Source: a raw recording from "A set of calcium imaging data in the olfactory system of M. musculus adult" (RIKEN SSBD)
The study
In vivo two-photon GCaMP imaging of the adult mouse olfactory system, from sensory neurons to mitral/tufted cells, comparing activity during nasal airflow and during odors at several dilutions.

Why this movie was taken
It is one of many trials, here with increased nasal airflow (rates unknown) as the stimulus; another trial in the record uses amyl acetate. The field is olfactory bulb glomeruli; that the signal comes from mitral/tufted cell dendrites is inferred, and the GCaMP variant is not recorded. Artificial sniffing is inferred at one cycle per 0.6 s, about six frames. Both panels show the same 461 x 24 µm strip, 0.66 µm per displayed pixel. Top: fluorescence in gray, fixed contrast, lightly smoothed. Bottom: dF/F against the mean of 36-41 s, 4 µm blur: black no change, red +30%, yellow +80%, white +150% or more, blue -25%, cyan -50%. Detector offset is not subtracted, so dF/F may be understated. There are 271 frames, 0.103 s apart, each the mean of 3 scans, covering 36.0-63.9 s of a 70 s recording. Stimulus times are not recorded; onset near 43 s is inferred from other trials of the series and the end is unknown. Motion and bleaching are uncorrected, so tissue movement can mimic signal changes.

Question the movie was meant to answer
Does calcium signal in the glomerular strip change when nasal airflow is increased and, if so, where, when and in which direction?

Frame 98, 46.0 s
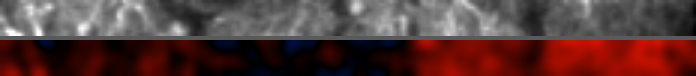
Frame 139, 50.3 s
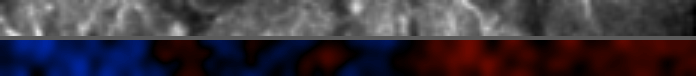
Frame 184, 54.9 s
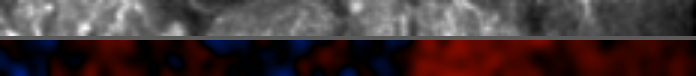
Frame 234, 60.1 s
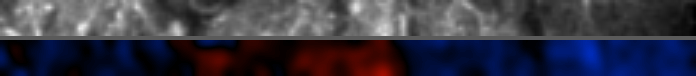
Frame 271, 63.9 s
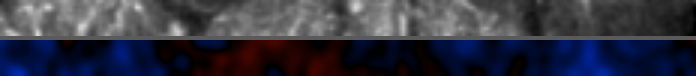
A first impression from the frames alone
Calcium falls below rest for at least eight seconds, and the drop does not scale with the earlier response. Seen: from about 55-56 s three glomeruli go below their resting mean, lowest at 57-58 s by roughly 10-15%, and do not recover fully by the end. The thick-dendrite glomerulus rose only about 14% on average yet falls as far as the two that reached 40% or more. Inference: simple adaptation scaled to prior activity would predict a smaller drop there. A shared fall in airflow drive, lingering presynaptic inhibition or hyperpolarised mitral/tufted cells could equalise the drops; bleaching or focus drift could add to them.

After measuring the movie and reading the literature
Glomeruli dip below rest after stronger nasal airflow
After a spell of stronger airflow through a mouse's nose, calcium in three of five smell-processing clusters fell about 10% below its resting level and stayed low for the remaining eight seconds, and the cluster that had responded least of the three fell as far as the others; the cause is unknown.

No unstimulated trial, flow trace or reference channel exists here, so what causes the fall was not tested. My own narrower idea, that resting sniff drive sets its depth, also failed to beat response size in the airflow trial when retested.

What is seen is firm. Mitral and tufted cell glomeruli in this strip pulse with the 0.6 s artificial sniff at rest: G1, the thick-dendrite one, by 7.3%, G4 by 5.3%, G5 and G3 by about 3%, and G2 by 0.5%. Stronger airflow at about 43 s raises G4 and G5 by a third and G1 by 14.5%. Near 56 s the signal drops. Three of five glomeruli, G1, G4 and G5, reach 12.4, 11.2 and 9.0% below rest and are still 6-8% below in the last 2 s. G1 had sunk slightly below rest by about 50 s, so part of its fall came earlier. In the one other movie, an odor trial of the same field, the same three fall by 10, 21 and 13%, and G3 by 4%.

Could the processing make this? Averaging three scans gives six frames per sniff, enough to follow the cycle. The 4 um blur can mix neighbours at edges, but inset regions give the same selective falls. Percentages depend on detector offset; the ratio of fall to response does not, and it is 1.04 in G1 against 0.35 and 0.33 in G4 and G5, with the same order after odor. The fixed 36-41 s reference and the cut at 63.9 s limit knowledge of true rest and recovery. In-plane motion is worth about 1% or less. G2 and G3 stay level or rise, against bleaching. G1 loses contrast, so a small axial shift may contribute.

So the fall is not one common fraction of the response. G2 makes the point too: it rises 76% with odor and ends within 2% of rest, having almost no resting pulsing. But response history matters, since G4 and G5 fall further after odor, and G3 rises after airflow despite pulsing at rest. Pulsing shrinks strongly in G4 after odor (4.8 to 0.7%) yet little in G1 (7.2 to 6.3%).

I favour (about 50%, inference) a temporary loss of resting sniff-driven activity. Adaptation, inhibition and hyperpolarised cells are indistinguishable, and lower later flow remains a serious rival. The nearest opened paper, PMC13116878, reports unequal, partly airflow-driven resting activity that permits decreases. The likely source paper was not opened. This is a modest case of a known kind, from one airflow trial in one field.

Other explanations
Shares are exclusive of the best explanation's 50%.
1. Fall set by the earlier response alone, with glomerulus-specific gain: about 15%. For: deeper G4 and G5 fall after odor. Against: G1 falls by 0.9-1.0 of its response and G4, G5 by 0.14-0.35; G2 falls by under 0.01 of its odor response.
2. Lower flow after the stimulus than before it, or changed nasal resistance: about 18%. For: G1, G4, G5 lose mean and modulation together. Against: it recurs in the odor trial, and G3 modulation rises after airflow. Not testable without a flow trace.
3. Axial shift as main cause: about 8%. For: G1 contrast drop, G1 slow decline before offset, pattern correlation loss in G5 and odor G4 (0.957 to 0.899). Against: abrupt, selective, repeated, and sniff modulation nearly vanishes in odor G4.
4. Slow spontaneous or state fluctuation: about 6%. Resting cycle means vary 2-3% SD over only 7 s and G2 drifts by 4% on its own; recurrence at the same time argues against.
5. Bleaching: about 3%. Level or rising G2 and G3 and the abrupt step argue against.
Within the best explanation, lasting GABA-B presynaptic or other inhibition, peripheral sensory adaptation and mitral/tufted hyperpolarisation cannot be ranked from these movies.

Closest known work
Nearest opened, PMC13116878 (passages): awake mouse, stable glomerulus-specific resting calcium, driven partly by airflow-evoked sensory firing, said to permit graded decreases. Same: unequal resting activity that leaves room to fall. Differs: steady-state ratiometric sensor; no fall after an airflow step in the passages read. What is left as new is only that fall's time course and its mismatch with response size, in one airflow trial.
PMC3027679 (passages opened): rat mitral/tufted spontaneous firing is lower at low nasal flow. Same: airflow sustains output. Differs: spikes; no after-flow undershoot in the passages.
PMC8059884 (passages opened): mitral/tufted calcium suppression usually goes with reduced glutamate. Same: fall below rest. Differs: odors, window ends 0.5 s after odor.
PMC11908152 (passages opened): suppression of mitral/tufted glomeruli attributed to intra- and interglomerular inhibition; greater excitation goes with greater suppression. Differs: odor concentration series.
PMC7378796 (passages opened): sniff-locked GCaMP6f signals; no airflow step.
PMC3610170 (passages opened): mitral/tufted GCaMP2 responses predicted from sniffs; no matching undershoot.
PMC12506969, PMC5719977, PMC8474650, PMC4585128, PMC4672005 (keyword passages only): airflow discrimination or odor adaptation; no undershoot passage matched, which does not show absence.
PMC6596515 (airflow in the bulb): not in the open collection.

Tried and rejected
First colour decoding clipped strong responses; recalibrated and redone. First registration call failed, replaced in a check. Main-cause status of in-plane motion, bleaching and repeated frames was rejected. The claim that resting sniff amplitude predicts depth better than response was retested in absolute units with inset ROIs and leave-one-out: it did not hold in the airflow trial, so it was narrowed. Odor-trial z-scores in a check were dropped because a baseline cycle includes onset.

